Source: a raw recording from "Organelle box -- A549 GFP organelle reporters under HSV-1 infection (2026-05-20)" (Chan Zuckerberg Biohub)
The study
Live A549 human lung adenocarcinoma cells, each well carrying one GFP-tagged organelle marker, were left uninfected or infected with mCherry-tagged herpes simplex virus 1 (HSV-1) at MOI 3 and imaged every 3 h on a spinning-disk confocal. The collection allows organelles to be compared with and without infection.

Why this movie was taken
It is one field of the uninfected control, well D2 (9 fields with this marker); infected counterparts are in well C2 (16 fields). Top left: GFP-tagged MAP4, a microtubule marker, maximum projection that may not span the whole cell depth. Top right: label-free phase, one plane. Bottom left: viral mCherry channel, one plane; no virus was added here. Bottom right: Hoechst (DNA), one plane. There are 8 frames, at 0, 3, 6, 9, 12, 15, 18 and 21 h after virus was added to the infected wells; 0.349 µm per pixel. Fluorescence is reduced in size, with fixed contrast and gamma 0.7, so the brightest parts can saturate. Bleaching, drift and focus are uncorrected. Cells can move, divide or detach unseen between frames. Fields of a well may overlap and are not independent replicates. The field was not chosen for what it shows.

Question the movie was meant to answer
Without infection, how do the MAP4 signal, cell outlines, cell cover and nuclei look over 21 h, and do they change?

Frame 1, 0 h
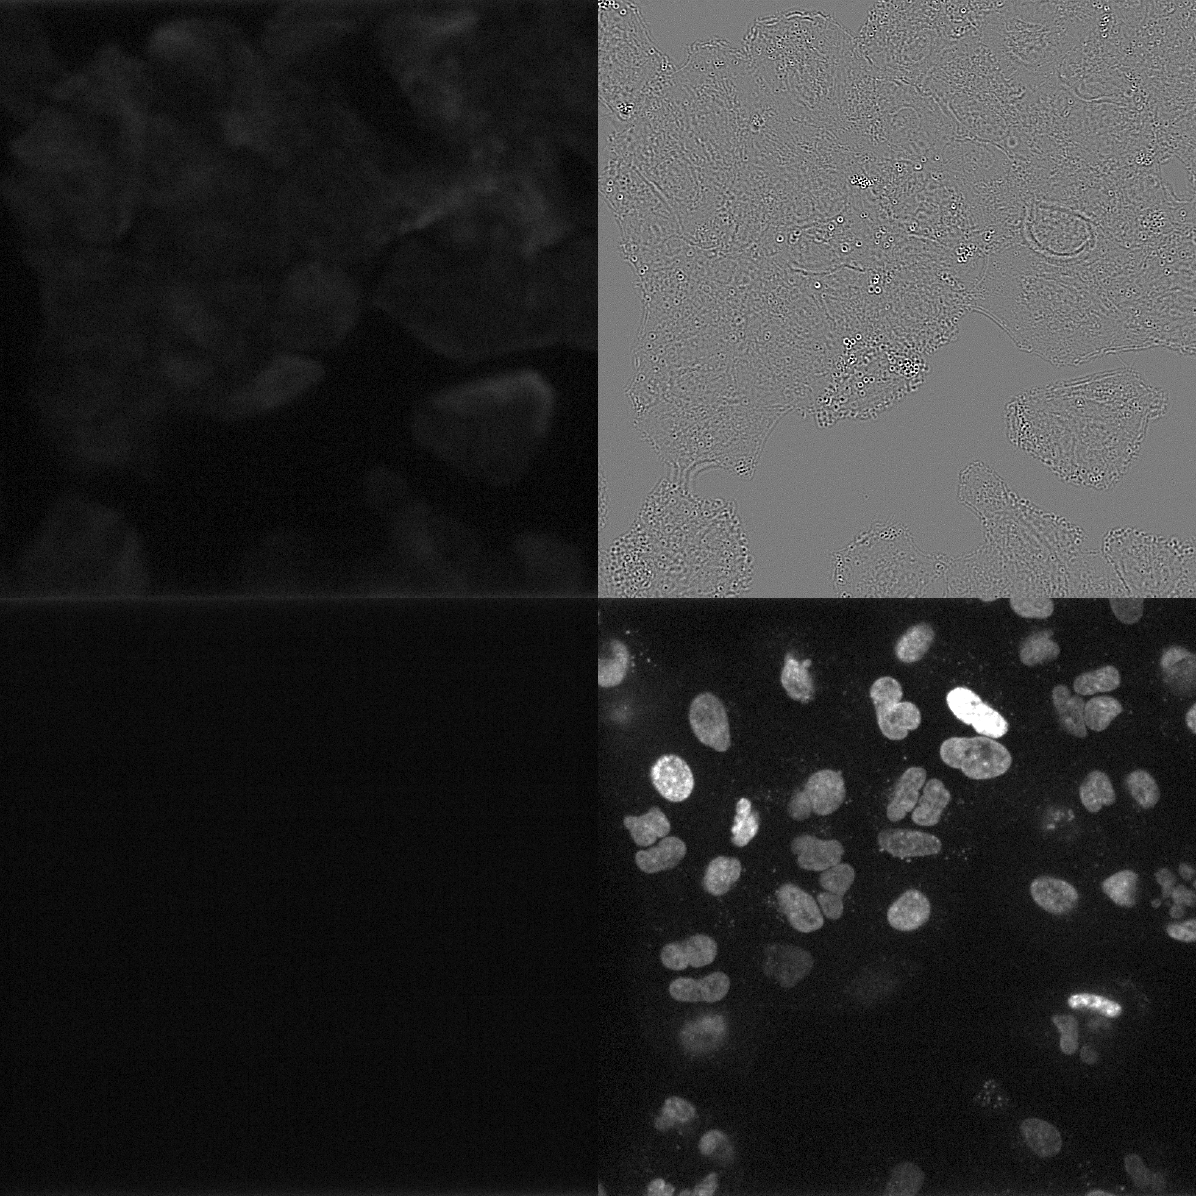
These are A549 cells, a human lung epithelial tumour line that normally spreads, crawls and divides as a loosely joined sheet. MAP4 binds along microtubules and stabilises them. The microtubules in turn position organelles, carry cargo and build the mitotic spindle. In other work, incoming HSV-1 capsids ride microtubules to the nucleus; this virus-free well sets the baseline for that comparison, and its mCherry channel is empty as expected.

At the start the cells are well spread, forming a continuous but subconfluent sheet with thin, scalloped margins and a few separate cells; about a fifth of the field is open substrate. GFP-MAP4 is weak and blurred even at margins that phase shows sharply, so the fluorescence planes probably missed the best focus. Cell-to-cell differences are visible, but neither marker level nor filament architecture can be judged here.

The nuclei are far from uniform. Many are lobed or closely paired, and one cluster within the sheet is broken into small pieces, suggesting multinucleation or earlier faulty divisions, though cell borders are too faint to assign every nucleus. A bright, bar-shaped nucleus lies beside smaller ones in an isolated, flat cell or cell pair; the flat shape argues against a metaphase plate, leaving a compacted or edge-on nucleus. A double-contoured oval within the sheet coincides with speckled DNA, so it is a rounded cell, either mitotic or dying. Abnormal nuclei therefore exist here without virus.

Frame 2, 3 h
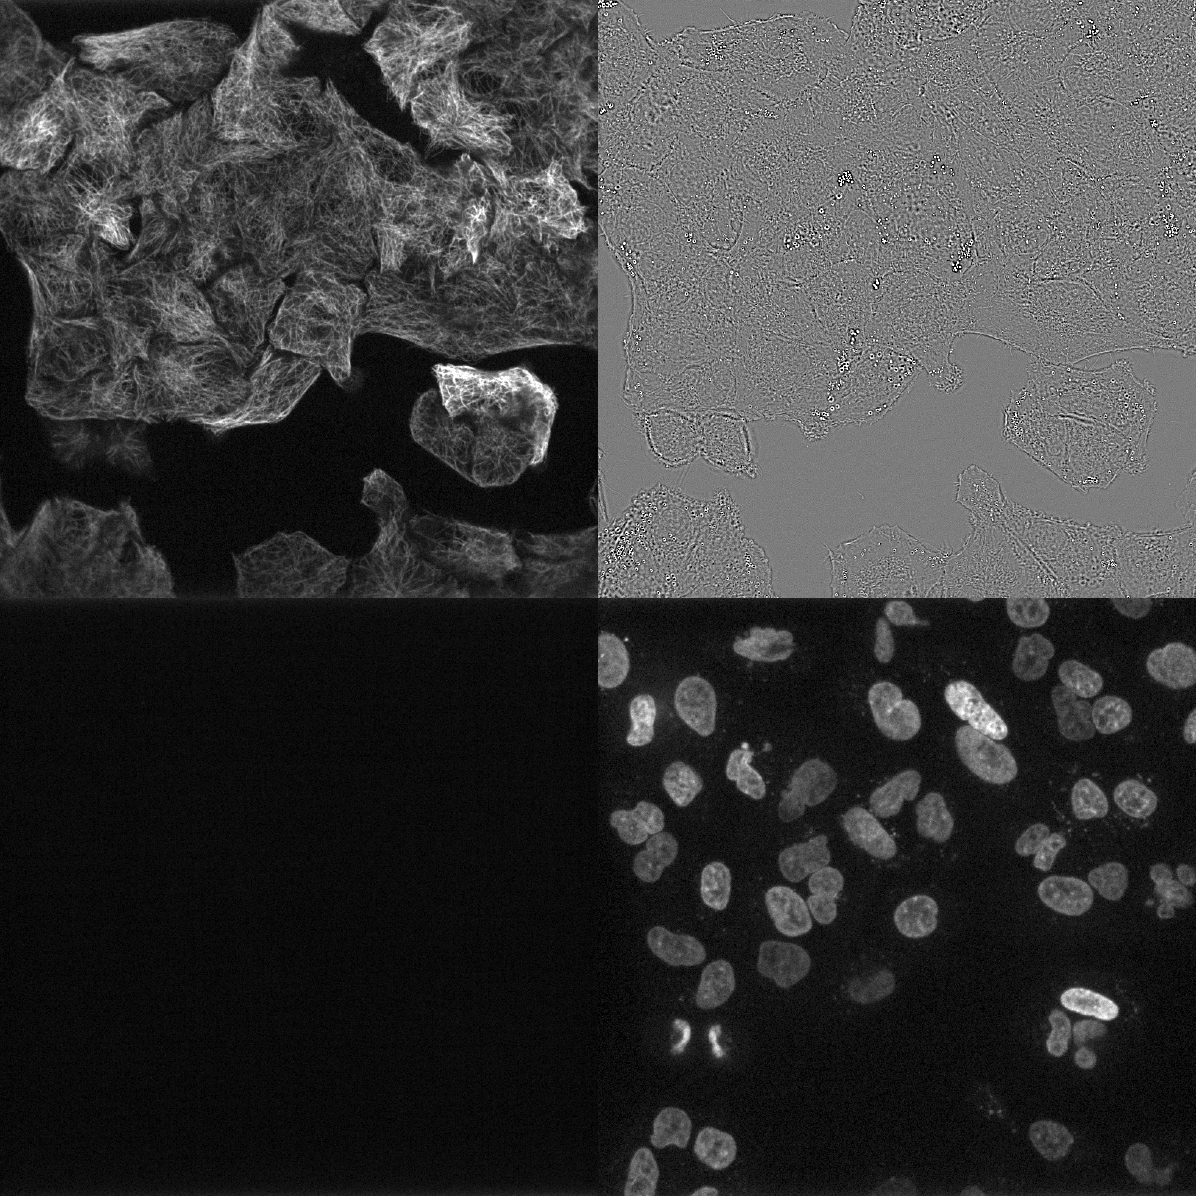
A cell at the lower-left edge of the sheet is dividing. Two separated, compact DNA plates lie in the two halves of a rounded, deeply pinched cell, and MAP4 marks a faint radial array around each pole, placing it in late anaphase or telophase with cytokinesis under way. A flat cell bridged this gap at 0 h, so it probably retracted and rounded up to divide.

MAP4 now resolves dense interphase microtubules throughout the sheet, bundled along some free edges. Since the earlier signal was blurred everywhere, this rise is mostly better focus rather than more MAP4 or more microtubules. Brightness still differs sharply between neighbours: the "isolated cell" looks like a strong expresser against at least one weaker one.

Two open readings from 0 h narrow. The bar-shaped nucleus is now a smooth oval, arguing against death, and the double-contoured body has given way to two small nuclei, so it was plausibly a mitotic cell.

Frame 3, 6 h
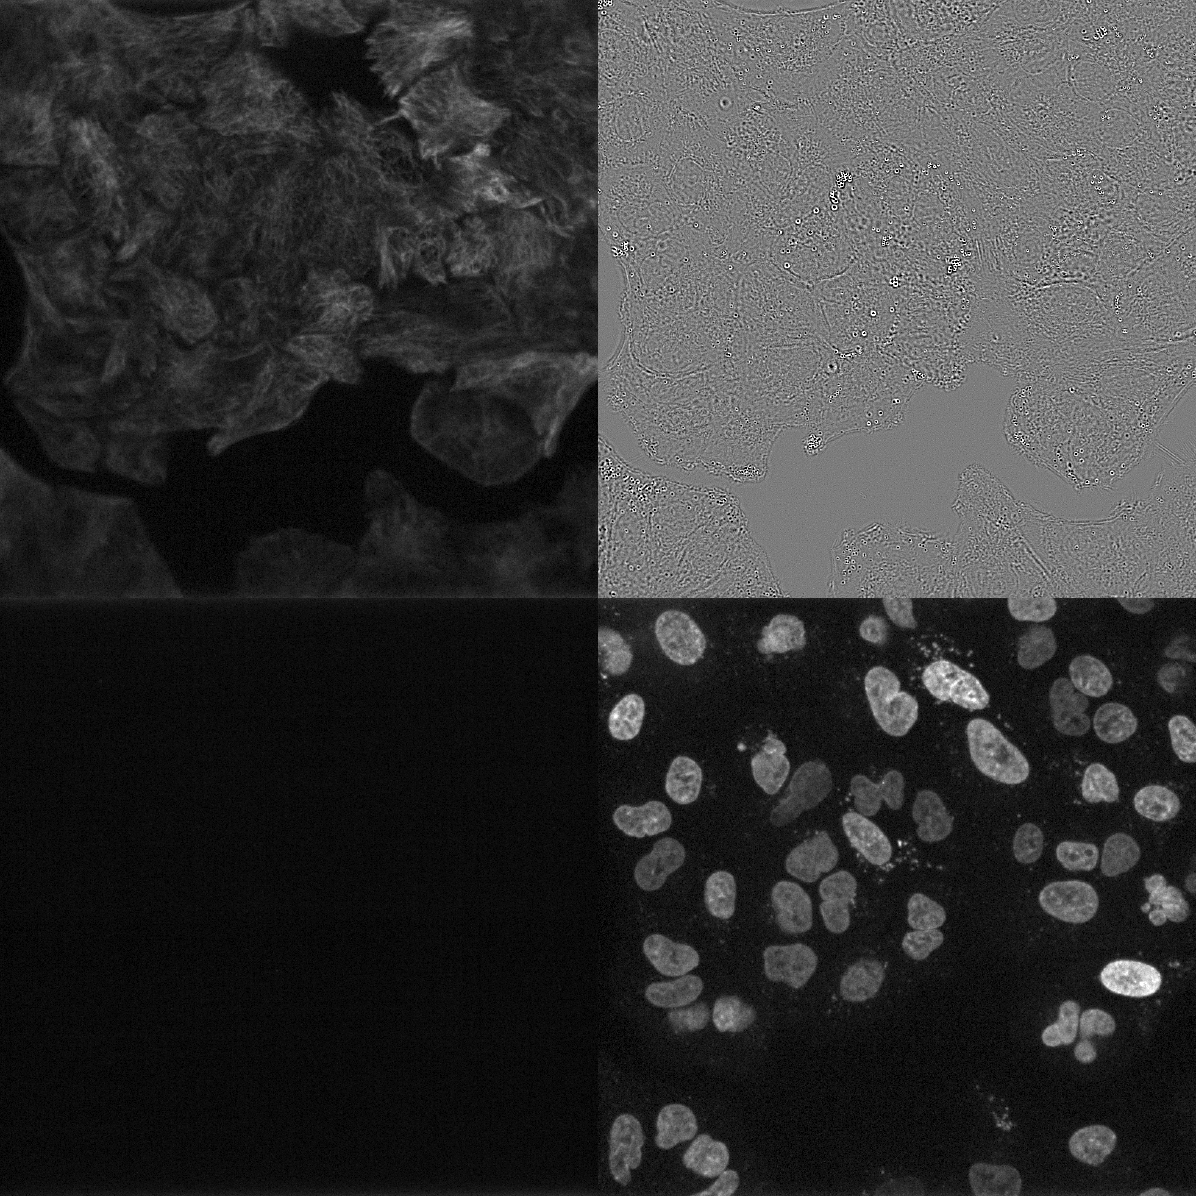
The dividing cell has finished mitosis and returned to interphase: where the pinched pair stood, two flattened daughters now spread at the sheet's lower-left edge, their nuclei rounded and decondensed. Their microtubules have presumably rebuilt interphase arrays, but these are too blurred to trace.

Another cell has probably divided unseen. Near the notch of the free edge, two smaller nuclei (about 150 and 135 µm²) separated by a cleft replace one round nucleus of about 220 µm², and MAP4 texture changes along the line between them, as at a new cell border. Higher in the sheet, a single nucleus now looks bilobed; there, reshaping is as plausible as division.

Spreading and crawling have narrowed several gaps. The strong MAP4 expresser has stretched into contact with the sheet, and the distance between its bright oval nucleus and the smaller nuclei of the rounder, weaker cell has grown from about 14 to about 24 µm. This supports two cells, the weaker probably multinucleate.

MAP4 is dimmer and its filaments blurred across the whole field while cells stay spread, so defocus, perhaps with bleaching, explains this better than microtubule loss. Nuclei stay sharp, with no widespread condensation or detachment.

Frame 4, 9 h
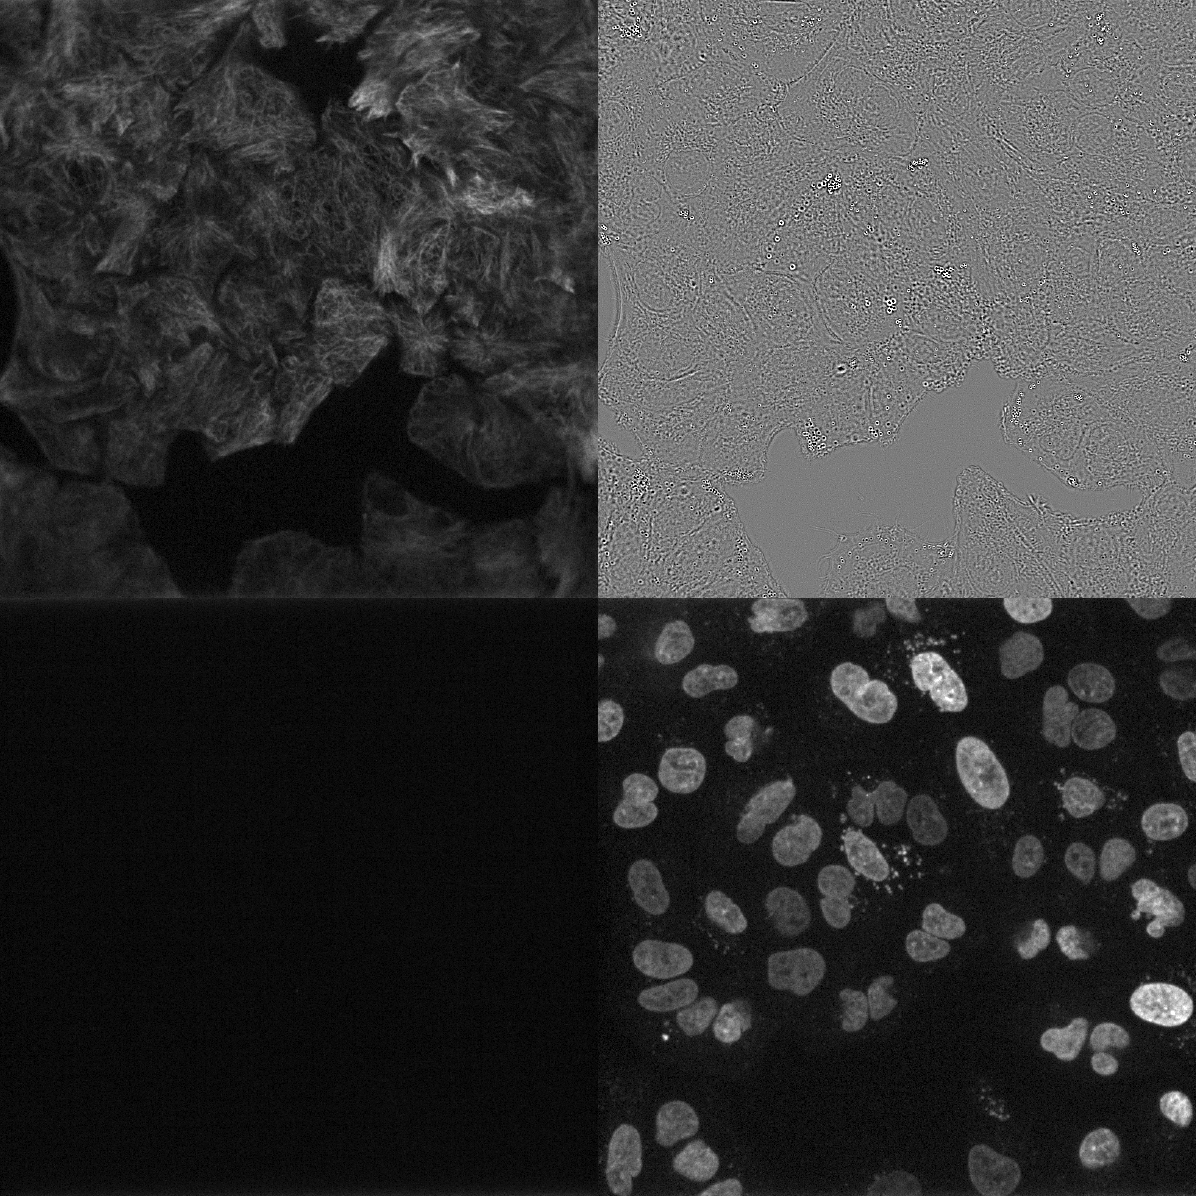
Cells kept dividing. In the right interior, the large oval nucleus of 6 h has been replaced by two small, close-set nuclei that are fuzzy or notched on their outer sides. MAP4 marks a star-shaped microtubule array at each, so these are probably daughters that recently left mitosis, with centrosomes rebuilding interphase arrays; the spindle stage fell between frames. A single nucleus at the lower margin has likewise given way to a smaller, notched pair, a second probable division, though less certain without clear asters.

MAP4 filaments are modestly brighter and sharper again throughout the sheet, which fits defocus at 6 h better than microtubule loss. The signal stays well below 3 h, however, so some bleaching cannot be excluded. Margins keep remodelling, but the main gap stays open.

The multinucleate cell keeps its three bodies and the fragmented nucleus persists, so abnormal nuclei here can last for hours in attached cells. Hoechst-positive specks surround several intact nuclei, possibly lysosomal dye, mitochondrial DNA or engulfed debris; without virus, they cannot be viral.

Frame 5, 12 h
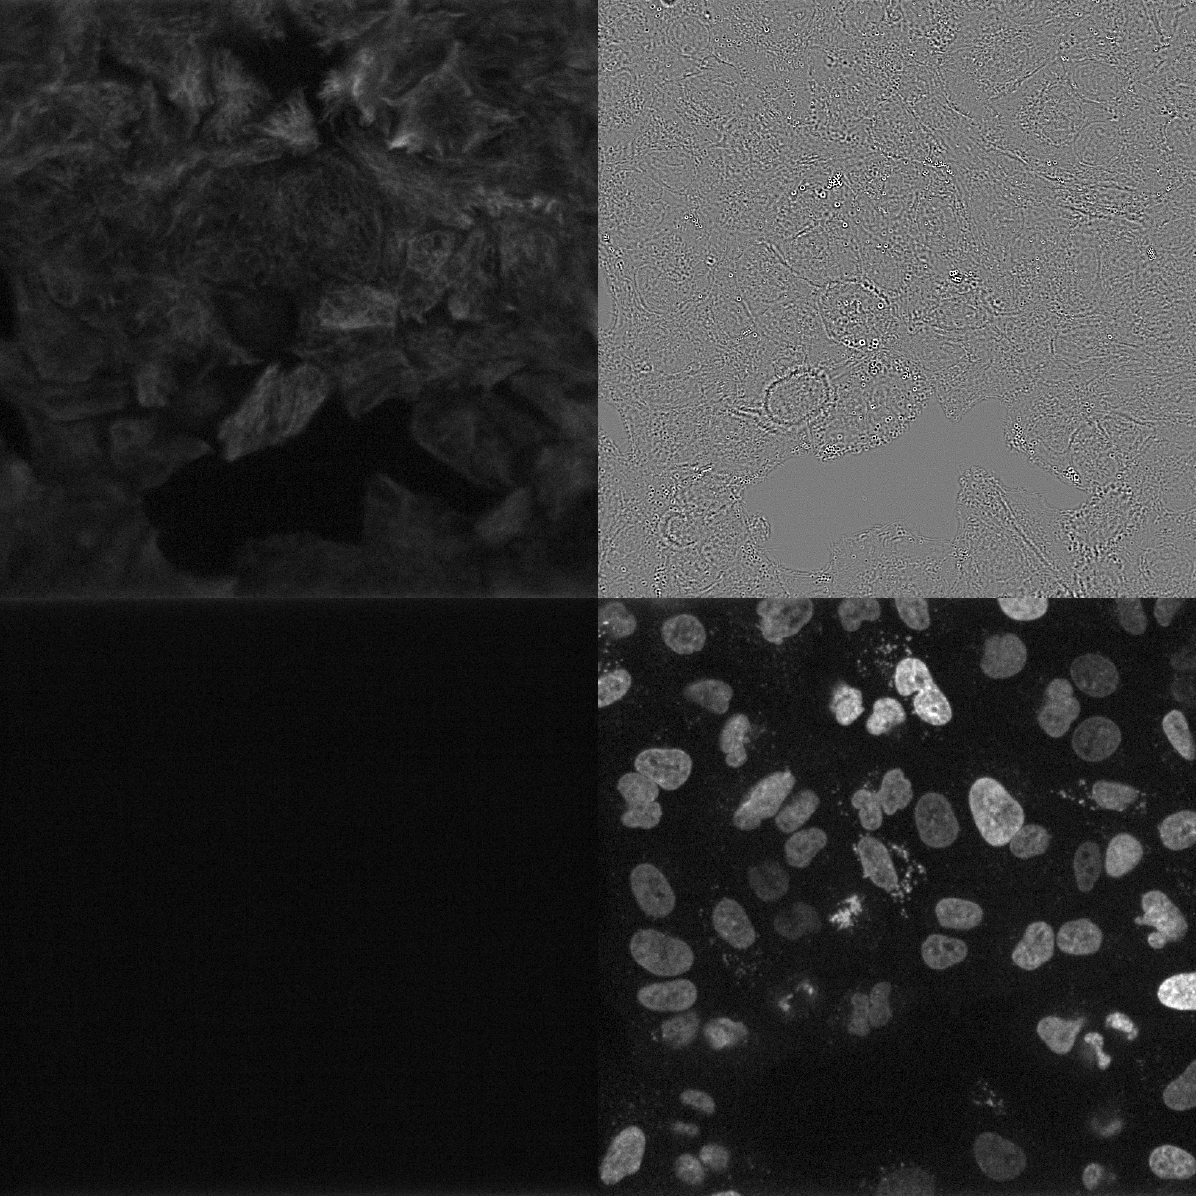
Cells in the sheet are entering and leaving mitosis at several places. Just behind the free edge, two cells have rounded up where a bilobed and a polygonal nucleus lay at 9 h. One holds spiky, condensed chromosomes, fitting prometaphase; the other has two or three condensed clumps, either a mitotic plate cut by the single plane or early death. Neither shows a resolved MAP4 spindle, probably because these taller cells lie partly out of focus.

At the lower left, four small, close-set nuclei have replaced two larger ones beside a rounded outline, so two neighbouring cells probably divided. High in the sheet, a bilobed nucleus has given way to two compact, fuzzy ones beside fan-shaped microtubule arrays, probably new daughters. The MAP4-dark patch next to them is not bare substrate: phase shows cell texture there, and a bright nucleus ringed by Hoechst specks has travelled with the patch since 6 h, so it is a cell with little GFP-MAP4. The 9 h pair has grown larger and smoother, supporting recent mitotic exit.

In the supposed multinucleate cell, two bodies now look compact and bright while the third stays interphase-like. Nuclei sharing cytoplasm usually condense together, so two cells, one in late mitosis, now seem likelier, though death is possible.

Spreading has closed most of the left-hand cleft, and cells now surround the main gap. MAP4 dimmed field-wide again, as at 6 h, suggesting focus.

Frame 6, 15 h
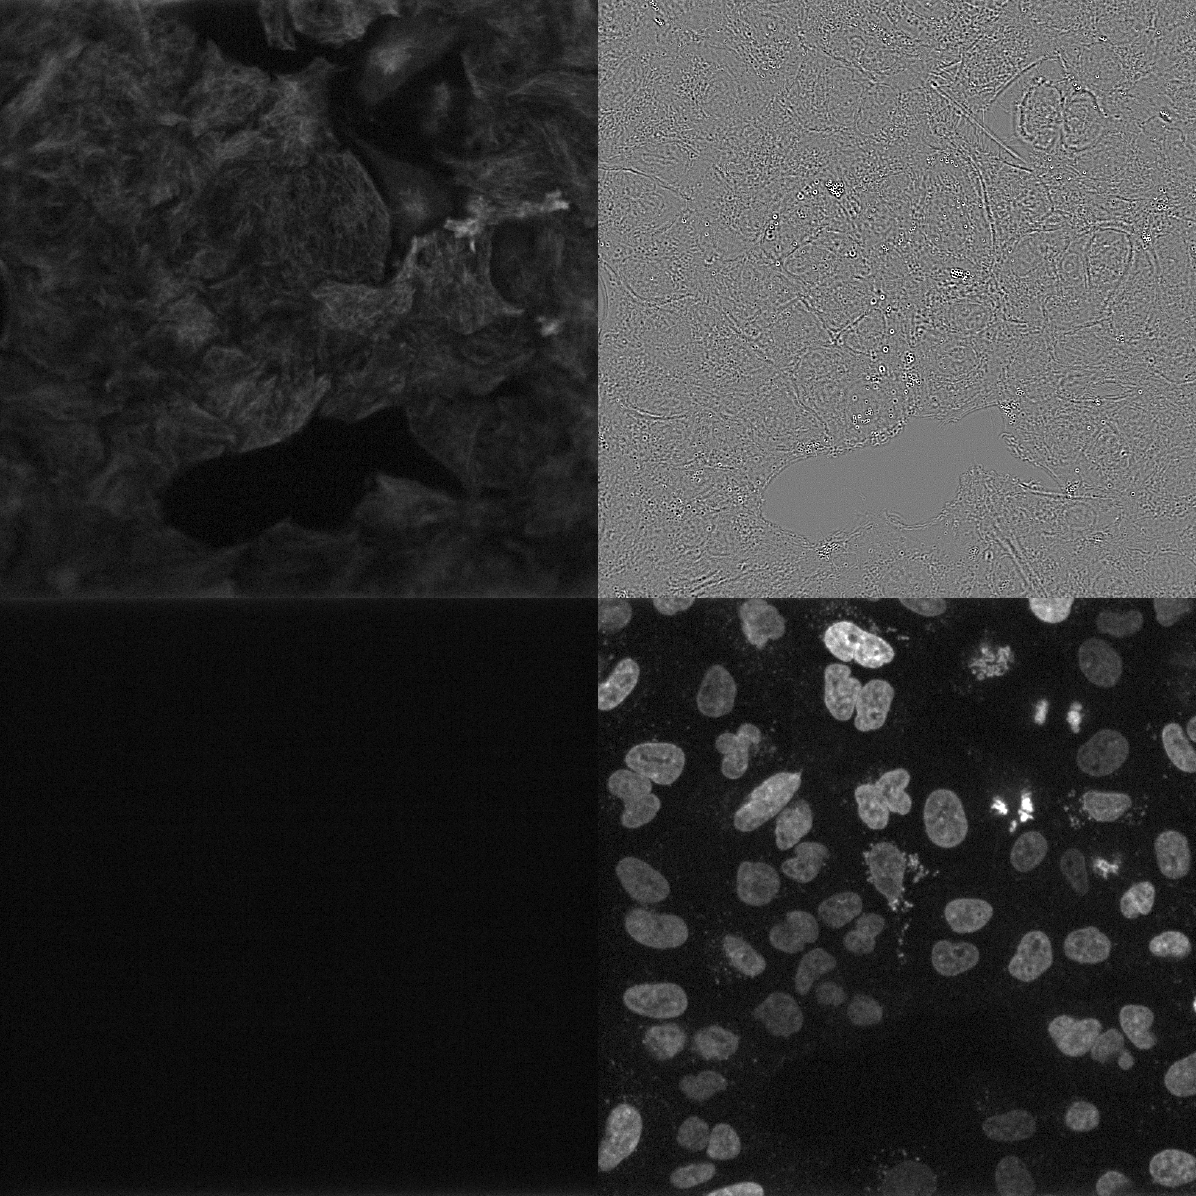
Several cells are in mitosis together in the upper sheet, at different stages. One nucleus has condensed into threadlike prometaphase chromosomes with MAP4 concentrated around them, probably an assembling spindle. A bilobed nucleus has been replaced by two compact plates in a deeply pinched cell, so lobing did not prevent chromosome segregation and cytokinesis. The large, bright nucleus beside them has become two uneven masses plus a separate fragment within diffuse MAP4 signal, suggesting faulty or multipolar anaphase, though death is possible. A fourth cell, just below, has rounded around one compact, irregular chromatin clump within a MAP4-poor hollow, probably in prometaphase or metaphase. Rounding bared only a small triangle of substrate beside the pinched cell; phase shows cell material in most of the other MAP4-dark space, where rounded or thin cells give little MAP4 signal.

Both cells that had rounded behind the free edge have flattened again among interphase-like nuclei, making mitosis likelier than death, though not every daughter can be matched. The two compact bodies in the former "multinucleate" group have also decondensed, supporting late mitosis at 12 h. The small body beside one may be a micronucleus: a satellite lay in this group before division, so it could be carried over or newly missegregated.

Spreading has narrowed the main gap further.

